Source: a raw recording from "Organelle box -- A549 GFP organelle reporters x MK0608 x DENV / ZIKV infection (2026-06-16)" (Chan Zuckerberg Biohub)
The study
Live A549 human lung adenocarcinoma cells carry one GFP organelle marker and one mCherry virus reporter. Wells are uninfected or infected with the virus matching the reporter, and receive MK-0608, an inhibitor of viral genome replication, or its solvent DMSO. The collection allows comparison across markers, infection and drug.

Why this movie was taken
It is one field of well C6, Zika virus with DMSO (no antiviral). Other movies with this marker show uninfected and MK-0608 (30 uM) wells. Top left: GFP-G3BP1, a stress-granule marker (maximum projection, which may not span the cells' depth). Top right: label-free phase, one plane. Bottom left: mCherry pAL17, a ZIKV translocation sensor; from general knowledge, such sensors are anchored in the endoplasmic reticulum and move to the nucleus when cut by the viral protease. Bottom right: merge, GFP green, mCherry magenta. Spinning-disk confocal, 0.353 µm per pixel. Four frames, at 0, 6, 12 and 18 h after the first; filming began a few hours after virus was added, dose not given. Cells may move, divide or detach unseen between frames. Gamma 0.7; bright parts can saturate; no bleaching, drift or focus correction.

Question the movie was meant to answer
Do the distributions of G3BP1 and the sensor change over 18 h, in which cells, and when?

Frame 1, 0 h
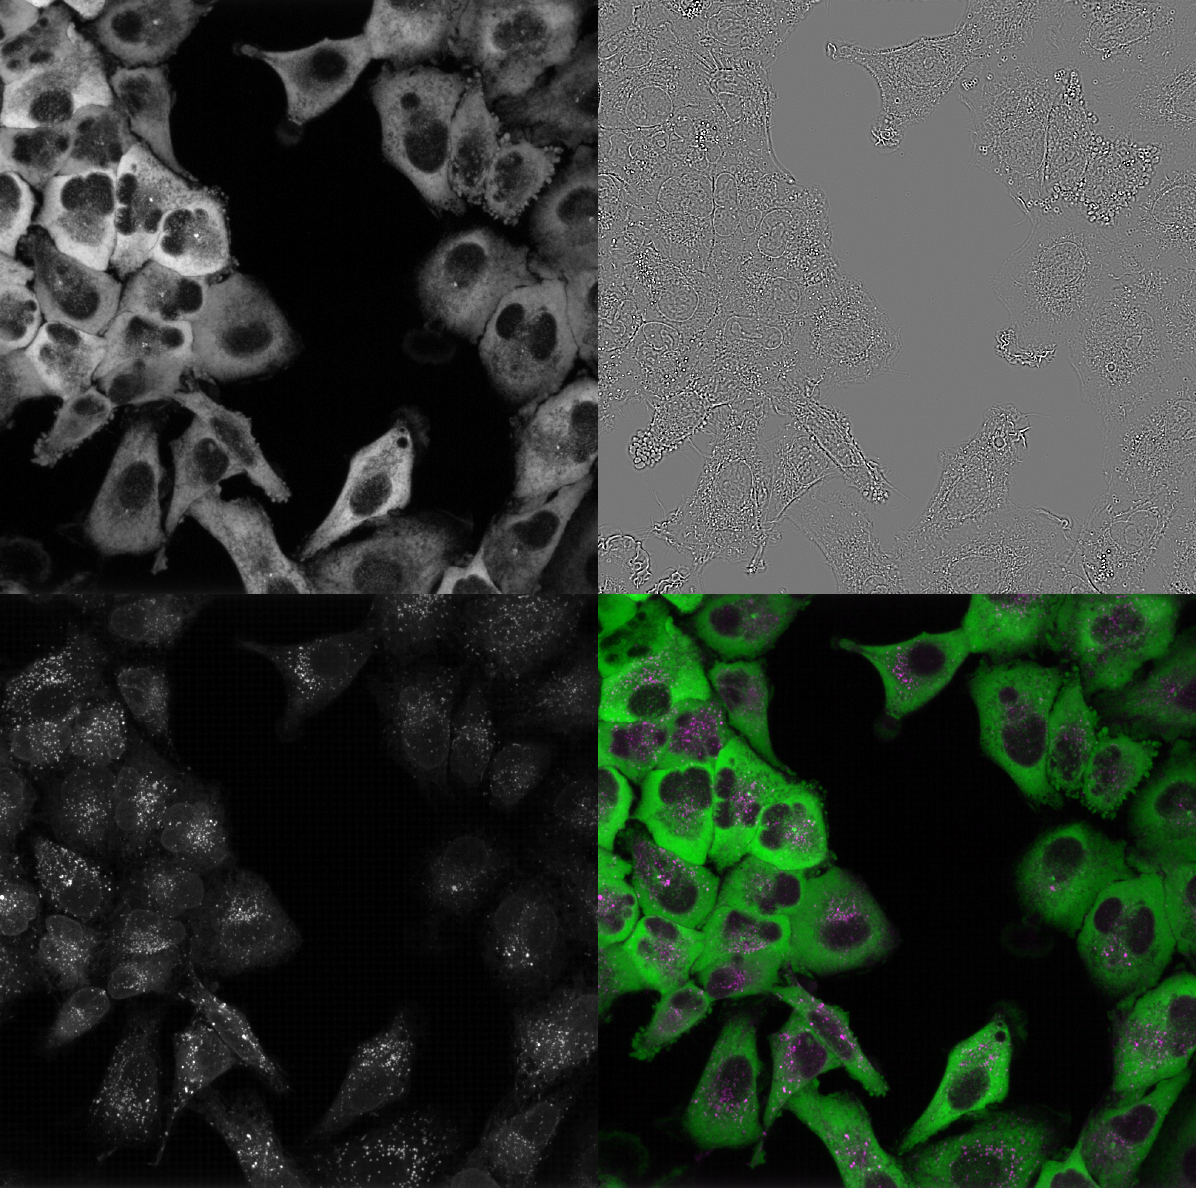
These are A549 lung epithelial cells a few hours into exposure to Zika virus, with no drug to restrain replication. Zika's RNA genome is translated at the endoplasmic reticulum (ER) into a polyprotein, which the viral NS2B-NS3 protease cuts; new genomes are then copied in remodelled ER membranes beside the nucleus. The sensor should stay on the ER until that protease releases its mCherry to the nucleus. G3BP1 is an RNA-binding protein that condenses with stalled mRNAs into stress granules when translation initiation is blocked, a response that flaviviruses are known to dampen.

At this point neither reporter sets the cells clearly apart from uninfected ones. G3BP1 is spread through the cytoplasm and kept out of nuclei, with only one or a few small foci in some cells, as in uninfected wells. The sensor lies in bright perinuclear puncta, perhaps lysosomes or aggregates, but also in a fainter cytoplasmic haze and nuclear rims, as expected for ER anchoring. A weak nuclear haze, most obvious in the crowded cells, is about level with the surrounding cytoplasm (median ratio 1.1; 1.2 in uninfected fields), so it is better read as background than as cleavage. Many nuclei are lobed or indented around a grainy, G3BP1-dimmer zone; replication compartments can form in this place, but uninfected cells look the same, so the shape does not mark infection. A few cells have blebbed margins, which uninfected cells also show, so this is probably stress or movement unrelated to the virus.

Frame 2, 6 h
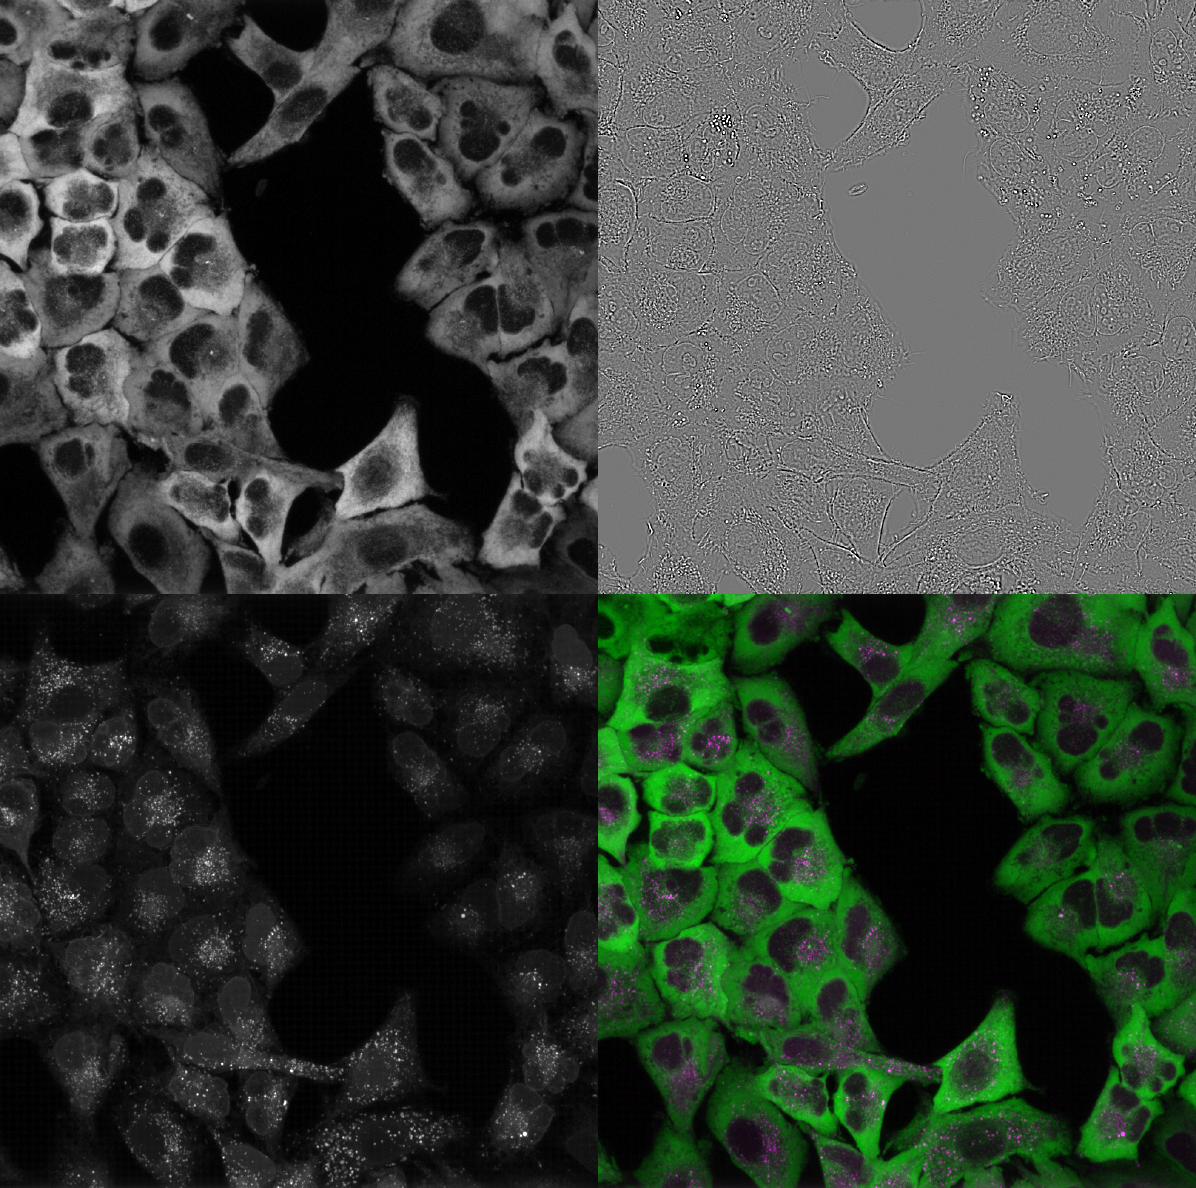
The viral protease may now be starting to free mCherry in some cells. Smooth nuclear sensor signal is visible in more cells on both sides of the gap, and the median ratio of nuclear to nearby cytoplasmic signal rises from about 1.1 to 1.6, while uninfected fields do not rise. The step is weak: another infected field of this well rises only to 1.3, little more than infected cells given MK-0608, so it suggests early release without proving it. The response is uneven. In the bright spindle-shaped cell beside the gap the nucleus goes from level with its surroundings to about twice as bright, whereas the nucleus of the broad cell below it still shows no filling. Perinuclear puncta persist.

Deeply indented or lobed nuclei cupping a grainy, G3BP1-dimmer zone are common on both sides of the gap, but they are also common in uninfected cells at this time, so they do not report growing replication compartments.

G3BP1 stays diffuse, with only isolated foci, so these cells are not assembling stress granules widely; viral suppression or simply too little stress could explain that. Most blebbing has subsided, apart from fine blebs on the opposite gap edge, and cells have spread and rearranged into the gap, so the earlier blebbing was probably transient rather than progressive death.

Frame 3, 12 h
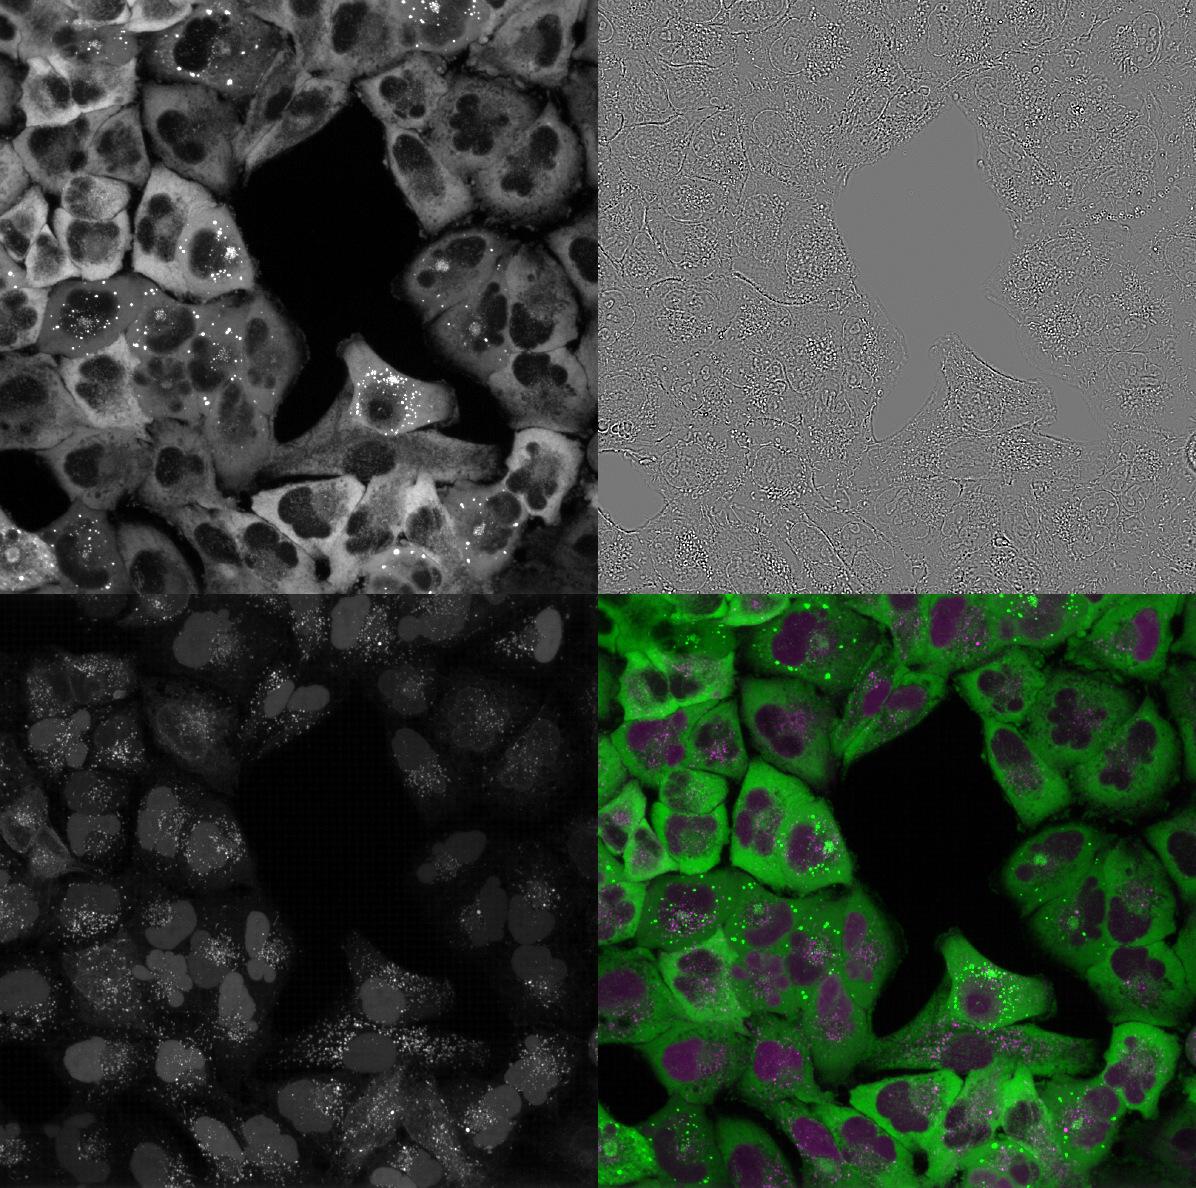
Viral protease activity has probably spread and risen, and G3BP1 now condenses in some cells. The sensor fills more nuclei, and more strongly: the spindle-shaped cell's nucleus is nearly four times as bright as its surroundings, and the broad cell below it, unfilled at 6 h, is now about twice. As nuclei fill, the diffuse ER-like sensor signal in the cytoplasm fades, whereas it does not fade in uninfected cells; together these fit release from the ER. Perinuclear puncta remain, so that pool is probably not what is being cut.

G3BP1 has condensed into many bright foci in about a dozen scattered cells, including the spindle-shaped cell but not its broad neighbour. Uninfected fields have no such cells. Several other strongly sensor-positive cells also keep diffuse G3BP1, so protease activity alone does not predict foci. Viral double-stranded RNA is the likely trigger, by either of two routes. PKR can phosphorylate eIF2α and stall translation, giving stress granules, which others saw in about 10% of Zika-infected A549 cells at 24 h [PMC10830107]; RNase L can instead produce small, round G3BP1 bodies in A549 cells [PMC7008361]. G3BP1 alone cannot tell these apart.

In several cells, finer foci also cluster in the zone cupped by the nucleus. G3BP1 has been placed in Zika replication complexes [PMC6613768], but another study found it not enriched there [PMC10830107], so these may be replication-linked or simply gathered in that zone. The cells remain spread and attached, without widespread death.

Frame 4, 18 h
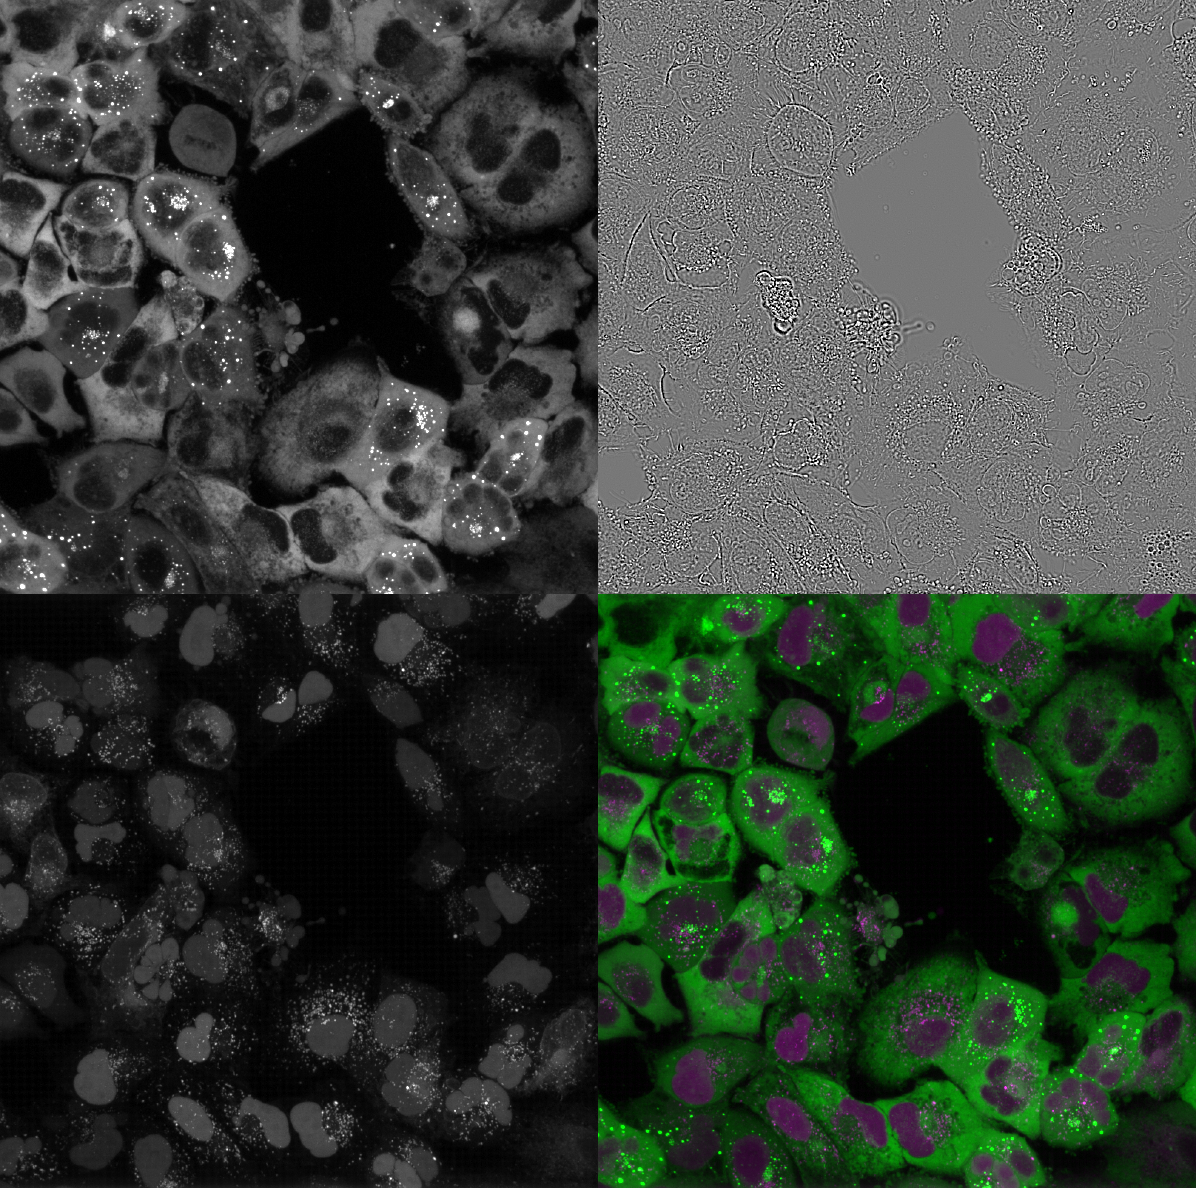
Infection is probably moving into a more damaging phase: more cells, now about twenty, carry G3BP1 foci, and a few cells appear to be dying. Both members of the pair beside the gap have dense foci, where only one did at 12 h; both nuclei were already sensor-filled then. The elongated cell on the opposite edge has also acquired foci after its nucleus had filled. The spindle-shaped cell apparently keeps its foci, favouring a sustained or recurring response over a brief one. Many foci still cluster beside the nucleus, where replication sites would be expected but are not marked here. The broad cell beside it, with its nucleus now more than four times as bright as its surroundings, still has mostly diffuse G3BP1, so strong protease activity need not bring condensation.

Shrunken, blebbing cells at the gap edges and within the sheet, also granular and refractile in phase, suggest apoptosis, but their earlier G3BP1 state cannot be traced securely, so foci cannot be called its cause.

A rounded cell with a plate-like G3BP1-poor band is probably in metaphase. Its sensor still sits on membranes around the plate, although freed mCherry should spread through a cell whose nuclear envelope has opened; it is therefore probably a cell with little protease activity and says little about whether infected cells divide.

Across the gap, two adjoining cells with lobed nuclei, separate at 6 h, now look like one very large expanse and have fused or overlap. Both had only weak nuclear sensor at 12 h and still do, so they are probably uninfected or infected late.

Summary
Zika translates its genome at the ER, cuts its polyprotein with NS2B-NS3 and copies its RNA in remodelled ER membranes. The protease should free the sensor's mCherry to enter the nucleus, while double-stranded RNA can drive G3BP1 into stress granules through PKR, or into smaller RNase L-dependent bodies in A549 cells [PMC7008361]. At 0 h, G3BP1 was diffuse apart from isolated foci, and the faint nuclear sensor haze matched uninfected cells. By 6 h, nuclear sensor had risen slightly in some cells, but G3BP1 had barely changed. At 12 h, about half of nuclei were clearly filled, the diffuse ER-like sensor had faded, and about a dozen scattered cells held many G3BP1 foci, some clustered beside the nucleus. At 18 h, about twenty cells had foci, and a few cells were shrunken and blebbing; one, with its sensor still on membranes, was probably in metaphase. This order fits protease activity preceding a patchy G3BP1 response, but replication, PKR, RNase L and translation were not measured. Lobed nuclei are no guide to infection, being common in uninfected cells.

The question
Yes, both distributions change, in many but not all cells. Nuclear sensor rises weakly by 6 h, then clearly at 12 and 18 h, on both sides of the gap, although perinuclear puncta remain and some nuclei stay dim. G3BP1 condenses later: multifocal cells first appear at 12 h, including the spindle-shaped cell and one member of the pair beside the gap; at 18 h both members and the elongated cell opposite have foci. In the spindle-shaped cell, the elongated cell and the second member of the pair, the sensor rises in the nucleus in an earlier frame than the foci appear. Many sensor-positive cells keep diffuse G3BP1. A second infected field of this well behaves the same way. Two uninfected fields, one with DMSO and one with MK-0608, show neither strong nuclear filling nor multifocal cells through 18 h, and two infected fields with MK-0608 show weaker or later filling and foci in only a few cells. The changes therefore depend on infection and probably on genome replication, though each condition is one well. Six-hour gaps prevent exact onset times and secure tracking of many cells.

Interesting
1. G3BP1 foci gather in the zone cupped by the nucleus at 12 and 18 h, and one cell at the gap's edge has a large, diffuse juxtanuclear G3BP1 mass at 18 h. These may be viral RNA-associated assemblies, stress granules or RNase L-dependent bodies. Position: confident; identity: low. Stain for double-stranded RNA, NS3 and TIA1 (less enriched in RNase L-dependent bodies [PMC7008361]), and compare RNase L-knockout cells.

2. Sensor-positive neighbours differ in G3BP1 state, and the gap-side pair gains foci at different times. In a small hand-picked set at 18 h, most of the brightest sensor nuclei belonged to cells with diffuse G3BP1; cells that condense G3BP1 may make less viral protein, or be at another stage. Difference: confident; cause: unknown. Image every 10 minutes, then stain phospho-eIF2α, with PKR- and RNase L-knockout cells as comparisons.

3. Two adjoining cells with lobed nuclei, which look like one very large cell at 18 h, keep little nuclear sensor and no obvious granules. They may be uninfected, infected late, resistant, or poor in sensor, and may have fused or merely overlap. Resistance is speculative. Stain membranes and measure viral RNA, sensor abundance and DNA content in many such cells.

